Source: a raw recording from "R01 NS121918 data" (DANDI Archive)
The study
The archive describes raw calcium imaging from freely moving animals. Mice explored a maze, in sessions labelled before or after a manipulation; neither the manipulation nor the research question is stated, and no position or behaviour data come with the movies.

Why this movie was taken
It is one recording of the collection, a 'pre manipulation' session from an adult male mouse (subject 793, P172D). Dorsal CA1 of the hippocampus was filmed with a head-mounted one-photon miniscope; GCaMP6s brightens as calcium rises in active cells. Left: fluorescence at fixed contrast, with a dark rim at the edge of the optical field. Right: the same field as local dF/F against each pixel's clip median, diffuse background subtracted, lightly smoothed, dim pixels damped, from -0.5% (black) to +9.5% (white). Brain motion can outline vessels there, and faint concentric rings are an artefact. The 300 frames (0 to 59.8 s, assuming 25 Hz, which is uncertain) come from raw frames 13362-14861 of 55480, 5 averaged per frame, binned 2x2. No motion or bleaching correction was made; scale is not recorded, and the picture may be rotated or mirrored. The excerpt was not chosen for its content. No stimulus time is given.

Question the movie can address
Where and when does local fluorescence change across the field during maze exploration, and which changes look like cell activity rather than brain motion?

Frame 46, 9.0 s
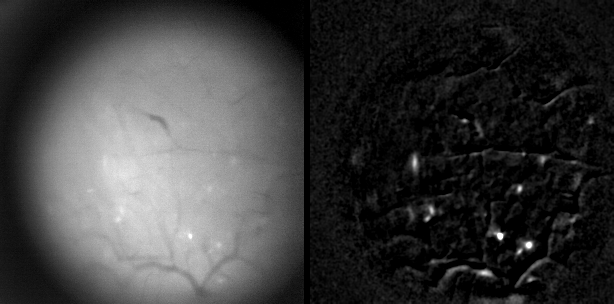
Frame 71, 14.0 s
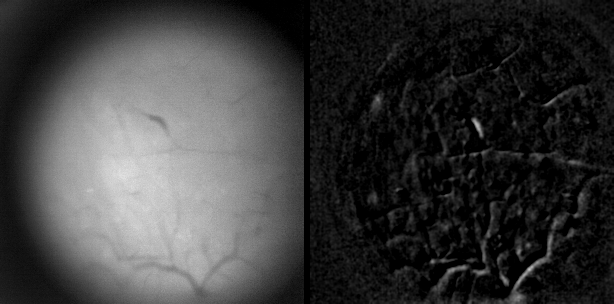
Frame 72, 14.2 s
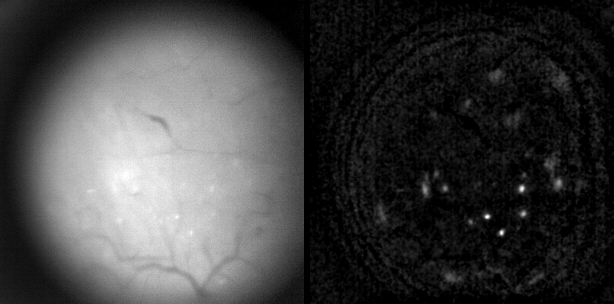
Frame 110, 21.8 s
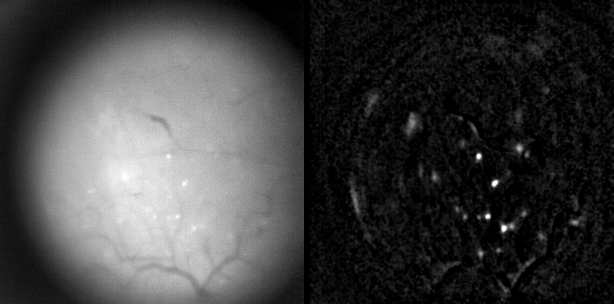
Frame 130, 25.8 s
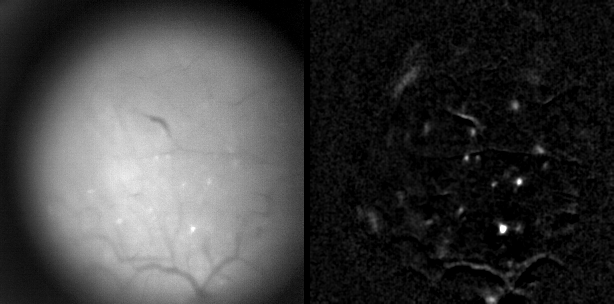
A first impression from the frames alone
A six- to seven-cell constellation at 9.0 s reappears almost intact at 47.8 s. Seen: the dominant cell near the fork, with the same wedge of haze on one side, returns to its place at 47.8 s. So do a cell beside it, one midway toward the thin vessel, one far along the thin vessel and a close pair in the bright tissue. The very bright near-fork cell of 9.0 s is not clearly repeated, its immediate neighbour being the stronger one, and a thin-vessel cell is added. The notes treated 47.8 s as a new combination. Vessel outlines match too, so displacement could help reveal the same cells. But 10.2, 11.8, 49.4 and 58.4 s have broadly similar outlines without most of the set. Inference: an assembly reinstated after about 39 s, from a return to one place and posture or from an internal event. The matching tissue displacement may itself reflect the same head posture.

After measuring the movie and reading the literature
Same hippocampal cell group lights up again later
Six mouse hippocampal cells that lit up together at about 9 s were all lit together again only at about 48 s (five of the six at 57 s), and such returns are common in this minute, as expected if a mouse goes back over parts of a maze, although its position was not recorded.

What cannot be tested comes first: there is no position or behaviour data, so the cause of the return is inferred, and only 1500 of 55480 raw frames were available.

The observation holds. After motion correction removed the vessel outlines, the six named cells are all active together in just 4 of 300 frames: 8.8-9.0 s and 47.6-47.8 s. Five of six return at 57.2 s. Independently shifted traces never gave six of six in 5000 trials, though the six were picked because they matched. The first reader was right that the bright second fork cell is missing later and that a thin-vessel cell is added, and missed the third return.

Processing is unlikely to have produced it. The median baseline and background subtraction are the same for every frame, there are no repeated frames, and the spots survive registration in the left panel. Averaging five raw frames can merge events within 0.2 s, so exact synchrony and ripple-scale order are untested. The excerpt was not chosen for this event. Displacement at the two times is nearly identical, but other frames with that displacement lack the set, and it appears at other displacements.

The interpretation is partly supported. The same cells do come back, but this pair is not special. I found 165 similar distant frame pairs in 55 clusters, where shuffles gave at most 5 pairs. After removing motion and brightness, 93 remain (shuffle maximum 3), and forward matches outnumber reversed ones 182 to 19. All 3 other movies, from other subjects, show recurrence.

Several measurements narrow the claim. Order is only loosely repeated: positive in 30 of 43 testable recurrences, median correlation 0.30; this pair's 0.81 is reached by 7.9% of random windows. The second and third returns gave -0.07 in wider windows. The single pair would not survive a search over all frame pairs, and without its four main cells it is no longer distinctive (p = 0.19). Stillness follows only 1 of 3 events.

Inference: place- or route-tuned CA1 cells firing again on a similar stretch of maze, about 75%. A shared posture or behavioural moment is the main rival, and similar alleys can evoke the same cells (PMC12040320). The nearest known work measured position and found CA1 ensembles representing place on each run, with large variability (PMC9314334). Nothing conceptual is left as new.

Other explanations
1) Motion/focus artefact: <3%. For: displacements at 45 and 239 nearly identical, (0.52, 0.88) and (0.53, 0.87) px; 45-239 similarity drops from 0.69 to 0.63 after regression. Against: of 11 frames from 70 on with displacement within 0.3 px only 239 matches; 240 and 287 match at other displacements; frames 60, 70 and 248 show 0 of 6 cells, 51 and 293 show 1 of 6. Focus was not measured separately.
2) Same posture, movement or behavioural moment rather than place: about 18%. For: the near-identical displacement; strong recurrences have more similar displacement than average (median 0.49 vs 0.78 px). Against: 47% of strong recurrences differ by more than 0.5 px; a still period follows the first event (0.11 px per frame, frames 51-70) but not the second (0.75) or third (0.32), which counts against a 'stop' signal.
3) Internal replay or ripple-linked event: about 3%. Against: a second-long time course while the brain is moving (0.36-0.47 px per frame). Untestable at 0.2 s averaging.
4) Chance: <2% (6 of 6 in 0 of 5000 shifts), with the post-hoc caveat.
5) Repeated or spliced frames: <1%. A brightness and position jump at 71/72 is outside both events.

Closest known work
Nearest, PMC9314334 (passages opened): calcium imaging of 151-497 CA1 cells per session in 12 freely moving mice running back and forth on a linear track; ensembles represent position on each run, with large run-to-run variability. Same: a CA1 ensemble returns at repeated visits with some members changed. Differs: position tracked, many trials. Left as new here: nothing conceptual, only this example without tracking.
PMC9065029 (passages opened): CA1 population-vector similarity across visits and weeks in freely behaving mice; rate maps, not single passes.
PMC12040320 (passages opened): place-field repetition in rats on a city-block maze; warns that similar alleys or trajectories can evoke the same cells.
PMC8775446 (abstract only): place-field formation in mice exploring a circular track, miniscope.
PMC5697915 (abstract only): awake replay, the internal-event rival.

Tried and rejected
First registration failed on a library argument, replaced in a check. First streak null included wrapped edges, redone in checks. Duplicate ROIs as the cause: merging leaves 94 of 96 and the result stands. Fork cell alone: removing it leaves 0.60, 0 of 1000 shuffles; removing two leaves 0.57, p = 0.002; removing four leaves 0.46, p = 0.19. A fixed three-way sequence: rejected. A stop/rest signal: still period follows only 1 of 3 events. Motion or brightness as the sole cause: rejected by regression.

